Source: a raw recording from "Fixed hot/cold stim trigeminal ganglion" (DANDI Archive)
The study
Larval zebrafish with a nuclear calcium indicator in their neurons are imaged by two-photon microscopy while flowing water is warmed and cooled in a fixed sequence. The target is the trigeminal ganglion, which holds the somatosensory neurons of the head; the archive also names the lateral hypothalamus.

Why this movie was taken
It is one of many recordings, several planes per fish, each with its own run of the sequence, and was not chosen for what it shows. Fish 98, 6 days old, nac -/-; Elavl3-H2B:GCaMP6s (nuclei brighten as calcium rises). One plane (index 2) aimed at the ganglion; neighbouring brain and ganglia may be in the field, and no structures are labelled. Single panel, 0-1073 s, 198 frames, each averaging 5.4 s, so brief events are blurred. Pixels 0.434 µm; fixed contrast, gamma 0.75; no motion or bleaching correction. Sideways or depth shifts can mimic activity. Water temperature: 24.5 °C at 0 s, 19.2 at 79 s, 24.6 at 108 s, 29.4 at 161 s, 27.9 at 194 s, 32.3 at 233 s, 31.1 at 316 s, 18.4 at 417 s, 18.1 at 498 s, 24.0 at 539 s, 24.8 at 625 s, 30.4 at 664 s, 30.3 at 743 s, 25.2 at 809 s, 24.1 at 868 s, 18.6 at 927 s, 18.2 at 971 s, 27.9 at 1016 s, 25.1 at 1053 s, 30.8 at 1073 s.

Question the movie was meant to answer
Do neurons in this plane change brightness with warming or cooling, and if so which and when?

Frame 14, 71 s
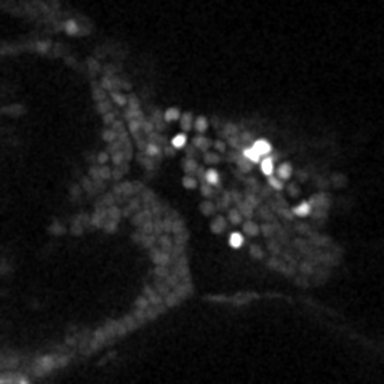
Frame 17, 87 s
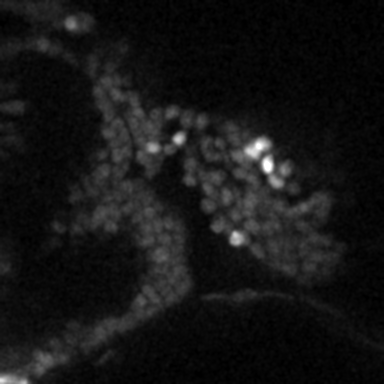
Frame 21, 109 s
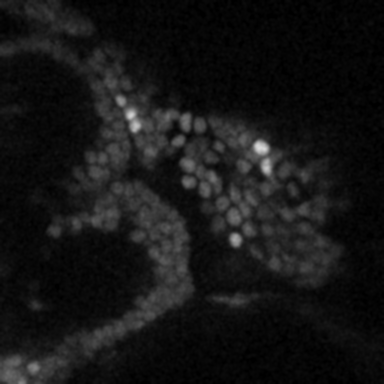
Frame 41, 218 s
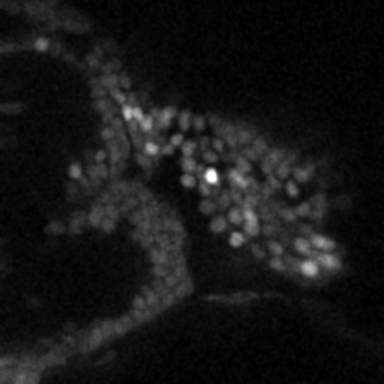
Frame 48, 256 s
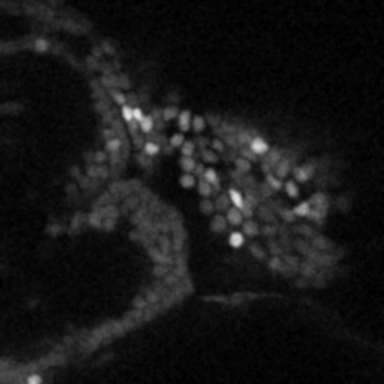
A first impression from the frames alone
The marginal neuron is suppressed by each warming and recovers while the temperature is steady. Seen: it is intense at 60-71, 474-490 and 888-986 s in cool water, and dims at 109-120, 517-577, 659-670 and 1008 s during or after warming. It also recovers without cooling: bright at 610 s in steady water near 24.8 °C, and brighter at 256-272 s in about 31-32 °C than at 212-245 s. Inference: brightness is not a simple readout of temperature. Steady activity plus a pause on warming and gradual recovery fits better, as in classic mammalian cold receptors (established knowledge). Such a cell would report both level and direction. Depth shifts at 87, 376-425 and 1008 s distort part of the record.

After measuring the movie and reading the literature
One fish head neuron dims at each warming
In one recording of a zebrafish larva, one neuron at the edge of what is probably the trigeminal ganglion dims in all seven warmings and brightens again on two near-steady stretches, rather like a mammalian cold receptor, but movement through focus adds to the change and a second recording of probably the same cell agrees only in part.

What could not be tested comes first: there is no calcium-insensitive reference, no recording with depth held, and no label for the cell. The one partial repeat, the next plane of the same fish, is mixed. Of two ramps with the probable same cell in view at both ends, it fell in one (0.58 to 0.28) and rose in the other (0.43 to 0.56, while depth also changed); it was bright at 1007-1013 s, just after warming.

Mammalian cold-sensing nerve endings fire at steady temperature, fall silent on warming and restart once adapted (PMC4591370). One nucleus at the ganglion margin in this recording behaves partly like that. It dims in 7 of 7 warming ramps, by 27 to 71 percent, and is the only one of 99 regions to dim clearly in all seven. Shifting the trace against the stimulus never matched this (0 of 189).

Movement in depth is the main rival. Neighbours dim too at 79-108, 498-539 and 971-1009 s. I therefore predicted the cell's brightness from its masked surroundings in nine ways. Every version left a drop in 6 or 7 of 7 ramps, which no shifted trace equalled (0 of 186), but the 196-220 s ramp disappeared. Between 545 and 660 s the surrounding nuclei look almost the same as the cell brightens and then dims.

Recovery without cooling occurred on 2 of 2 stretches tested, near 24.5 C and at 30.3 C, and survived depth matching (+0.33 to +0.42 and +0.15 to +0.36). The first is a step about 45 s after warming ended, not a gradual climb. The reader's 31-32 C example is weaker because the water was cooling.

Whether the cell reports direction as well as level is open. A rate term is negative in 12 of 12 depth models but beats shifted stimuli in 8, and adds almost nothing to prediction with local depth terms. An in-plane fit gave p 0.12. The long coolings, which should excite such a cell, did not brighten it, though the plane had moved.

In other fish, fish 80 has a similar cell (5 of 7 ramps) and fish 53 a possible one (6 of 7), neither depth-corrected; fish 83 has none with clear recovery.

Averaging to 5.4 s and smoothing blur timing but cannot make these dips; saturation understates those starting in the cold.

For this single cell, suppression by warming with recovery is about 70 percent likely. That it is a trigeminal cold afferent, and how it adapts, are inferences. At most it is a fish example of known receptor behaviour.

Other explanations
1. Depth or thermal movement alone (about 15%). For: depth follows the stimulus; neighbours dim in 3 ramps; 196-220 s residual is null; plane 3 brightness follows depth. Against: 0 of 186 shifts for depth-matched dips and recovery; neighbours do not fall in parallel at 139-161, 196-218 and 630-664 s. Depth matching is imperfect, and no calcium-insensitive channel exists.
2. Cold-level coding plus slow indicator and spontaneous bursts, no separate rate signal (about 35%, nested within the best explanation). For: local depth models, a check, step-like recovery. Against: recovery while the water was steady or slightly warming.
3. Indicator dimmed by heat (under 5%). Quiet brain does not dim likewise, and the cell recovers while still warm.
4. Neighbouring-ganglion or flow-sensitive cell (about 10%). Untestable: no flow record or labels.
5. Processing of the movie: averaging 13 raw frames (5.4 s), resizing and smoothing cannot create dips lasting tens of seconds locked to seven ramps, but blur the onset and step times. Saturation clips the cold peaks, so dip sizes from cold are underestimated. The whole run is shown, so no excerpting.

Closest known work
PMC4591370 (opened), the nearest: mammalian cold-sensitive endings fire tonically, fire more on cooling, fall silent on warming and restart at the new steady temperature. Same: suppression on warming and recovery at constant temperature. Differs: mouse cornea recordings and model near 33 C; here a nuclear calcium signal in one larval fish cell at 18-32 C with depth confounds.
PMC1087877 (opened): review; cold receptors adapt in vivo to prolonged cold; mammalian.
PMC5392520 (opened at passages): returned only references; nothing claimed from it.
From memory, unverified: heat-ON and heat-OFF cells in the larval zebrafish trigeminal ganglion; if correct, even the fish case is largely known.
Left as new: at most a fish example with recovery at constant temperature.

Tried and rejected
Gaussian width as a depth gauge: fits diverged at saturation. Depth matching plane 3 to this movie: weak (median best similarity 0.76 against 0.93 for consecutive frames). Fish 53 regions (210,238), (235,225), (201,217): near-identical traces, probably shared tissue signal, not counted. Fish 80's first plateau rise includes a spike near 620 s that another region shares, so it may be movement. Fish 80 edge regions were black early in the recording. Separate warming and cooling terms did not beat one rate term. Depth-only models do not generalise (cross-validated R2 from -3.3 to 0.50). Not possible here: calcium-insensitive reference, depth-held recording, equal warming steps.

